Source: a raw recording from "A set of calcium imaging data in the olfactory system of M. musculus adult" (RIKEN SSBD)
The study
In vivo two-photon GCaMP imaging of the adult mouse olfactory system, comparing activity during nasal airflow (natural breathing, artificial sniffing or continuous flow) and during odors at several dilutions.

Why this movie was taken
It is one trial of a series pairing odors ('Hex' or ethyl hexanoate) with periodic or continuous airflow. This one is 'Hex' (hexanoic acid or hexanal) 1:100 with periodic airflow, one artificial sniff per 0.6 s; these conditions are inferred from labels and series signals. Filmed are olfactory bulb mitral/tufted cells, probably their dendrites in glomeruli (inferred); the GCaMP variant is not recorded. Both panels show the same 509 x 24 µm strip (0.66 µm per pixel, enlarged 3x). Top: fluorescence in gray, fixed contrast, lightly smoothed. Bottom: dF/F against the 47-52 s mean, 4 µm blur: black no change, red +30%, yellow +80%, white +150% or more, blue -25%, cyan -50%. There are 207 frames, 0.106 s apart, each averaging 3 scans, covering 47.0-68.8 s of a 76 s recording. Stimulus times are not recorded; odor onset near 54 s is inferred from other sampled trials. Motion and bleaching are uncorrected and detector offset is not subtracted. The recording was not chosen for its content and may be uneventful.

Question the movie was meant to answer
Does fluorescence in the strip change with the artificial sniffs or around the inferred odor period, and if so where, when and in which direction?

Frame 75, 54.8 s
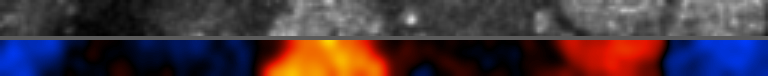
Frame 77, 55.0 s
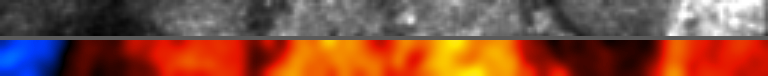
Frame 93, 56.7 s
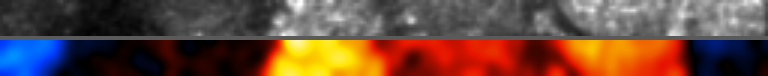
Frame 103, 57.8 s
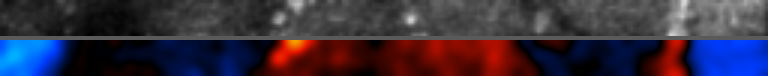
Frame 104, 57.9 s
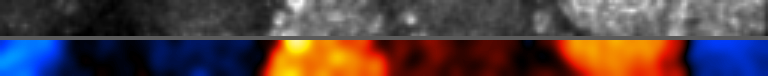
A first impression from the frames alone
Glomeruli adapt and facilitate in opposite directions while alternating at a fixed phase. Seen: the rounded neuropil's bursts grow from about 25% to 70% and the first glomerulus stays near 55-80%. Over the same pulses, the compact-spot neuropil falls from over 110% to about 20% while keeping a lag of roughly a quarter of a second. Known: glutamate input to mitral/tufted dendrites can adapt or facilitate, and its latency varies between glomeruli. Inference: the late glomerulus weakens as the early ones hold or strengthen. Early glomeruli could therefore be inhibiting the late one more with each sniff, so that latency order sets who survives. Its own receptor adaptation would look similar. Fading odor alone would not.

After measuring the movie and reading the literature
One odor: some glomeruli fade, another grows
In all three trials of one smell, filmed in a single field of a mouse's olfactory bulb, a late-responding spot fades over ten sniffs while an early one grows; similar opposite trends are already in print, and whether one causes the other was not tested.

The test that would settle the cause, imaging sensory input to these glomeruli with and without GABA receptor block, cannot be made from these movies. What follows is a confirmed pattern with an untested mechanism.

The reader described three odor-driven patches of mitral/tufted neuropil whose bursts go in different directions. The pixels agree. Over ten sniffs of Hex, the rounded neuropil (C) grows from 0.28 to 0.71 dF/F, the first glomerulus (A) stays within 0.58-0.86, and the neuropil beside the compact spot (B) falls from 1.13 to 0.20. Every column strip across B falls and every strip across C rises. B peaks about 0.2 s after A, although the first sniff's lag is 0.35 s.

All three Hex trials show it, one of them under continuous airflow (B last/first 0.33, 0.28, 0.15; C 2.44, 2.77, 2.04). None of three ethyl hexanoate trials does: B changes little and is in phase with A, A fades, and C is barely driven. Bleaching, focus, saturation, frame averaging and scan delay cannot explain opposite trends in the same frames that change with odor. Fading odor is excluded because A and C rise.

Does early activity inhibit the late glomerulus? The evidence is mixed. Against it, trend-corrected B peaks follow neither A nor C, in the same sniff (r 0.17 and 0.01, n = 27) or one sniff later (0.25 and 0.04, n = 24), though the two halves of B share these fluctuations at 0.85. Correlations below about 0.4 would be missed. G1 and E also fade, and E fades in ethyl hexanoate trial 4 with C barely driven. For it, C and B mirror each other in every Hex trial; their step changes correlate at -0.44 (p 0.029, uncorrected, and -0.32, p 0.15, without sniff 1); and on the second sniff B holds in the two trials where A dips but drops to 0.66 in the one where A does not and C jumps. Airflow differs between those trials.

I favour, by inference, glomerulus- and odor-specific dynamics inherited mainly from sensory input. Adapting and facilitating glutamate signals for one odor in one field, matched by mitral/tufted calcium, are published (PMC8059884). Habituation has been traced largely to the periphery (PMC4585128), although blocking ionotropic glutamate receptors reduces slow adaptation (PMC8578712).

What is left as possibly new is small: the late glomerulus adapts while an early one facilitates, and a second odor changes both lag and trends. It rests on one field, apparently one animal, and three trials per odor. The source paper was not opened and may show these trials.

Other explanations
1. Early glomeruli (A, C or unseen) increasingly inhibit B, as the reader proposed. For: mirrored trends in 3 of 3 Hex trials, the C-B change correlation and the second-sniff pattern. Against: no same-sniff or lagged residual coupling within n = 24-27; G1 and E also fade; E fades in trial 4 without C. Smooth inhibition would survive these tests. About 20% as main cause.
2. Feedback within glomerulus B or onto its terminals (GABA-B, periglomerular cells): not separable here from input adaptation. About 12% as main cause; likely a contributor.
3. Fading odor delivery. Against: C and A rise during the same pulses in 3 of 3 Hex trials. Under 2%.
4. Bleaching, focus drift, saturation, averaging or ROI error. Against: opposite signs in the same frames, whole-region column trends, gray and colour agreement. Under 1%.
5. Scan or sampling delay causing the B lag. Against: the same regions show about zero lag in 3 of 3 ethyl hexanoate trials. Excluded.

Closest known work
PMC8059884 (Moran et al. 2021; passages opened): closest. Successive inhalations give facilitating, adapting or suppressive glutamate signals depending on glomerulus, odor and concentration; in awake mice, in one field and for one odor, the most sensitive glomerulus adapts more while others facilitate. Latencies differ between glomeruli and are consistent across inhalations. M/T calcium matches glutamate. Left as new here: only that the late glomerulus is the adapting one and an early one facilitates, and that a second odor abolishes the lag and changes the trends in the same glomeruli; the passages read do not link latency to adaptation. Only passages, not the whole paper, were read.
PMC8578712 (passages opened): same diversity with pharmacology. Blocking ionotropic receptors reduces slow adaptation; GABA-B block changes gain but not inhalation-linked timing. Different: drugs and a glutamate sensor.
PMC4585128 (passages opened): glomerular habituation attributed to the periphery. Different: 30 s odor, wide field.
PMC6597857 (passages opened): M/T latency and duration diversity with artificial inhalation, not fully explained by input. Different: inhalation-triggered averages.
PMC6367436 (abstract opening seen in a check only): strong lateral inhibition is scarce.
PMC3761593 and PMC6666444: attempted, not in the open collection.

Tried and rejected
- First colour-decoding script failed and was rewritten.
- Quadratic detrending gave C-B amplitude correlations of -0.48, -0.73, -0.87 but also A-B of +0.32, +0.72, +0.61. Sniff 1 starts from the odor-free baseline and a quadratic cannot follow an exponential fall; replaced by sniffs 2-10 with exponential detrending.
- My earlier argument that B loses a third of its peak in trial 6 while A is unchanged is withdrawn as evidence against inhibition: C makes its largest step (+0.34) in that same sniff, and A's sniff mean rises by 1.2 in one of two windows tried (0.95 to 0.97).
- Sniff-mean residuals gave inconsistent signs across trials (A-B 0.60, -0.41, -0.02; C-B 0.57, -0.32, -0.13).
- B one sniff before A: r -0.33, p 0.12, n = 24; not significant, negative in 3 of 3 trials.
- A-C residual correlation (pooled -0.41, p 0.04) is +0.28 in trial 6 and may reflect 0.106 s sampling of sharp peaks.
- Per-sniff argmax lags sometimes hit window edges; replaced by phase.
- Decoded B with ethyl hexanoate is partly saturated; gray values were used.

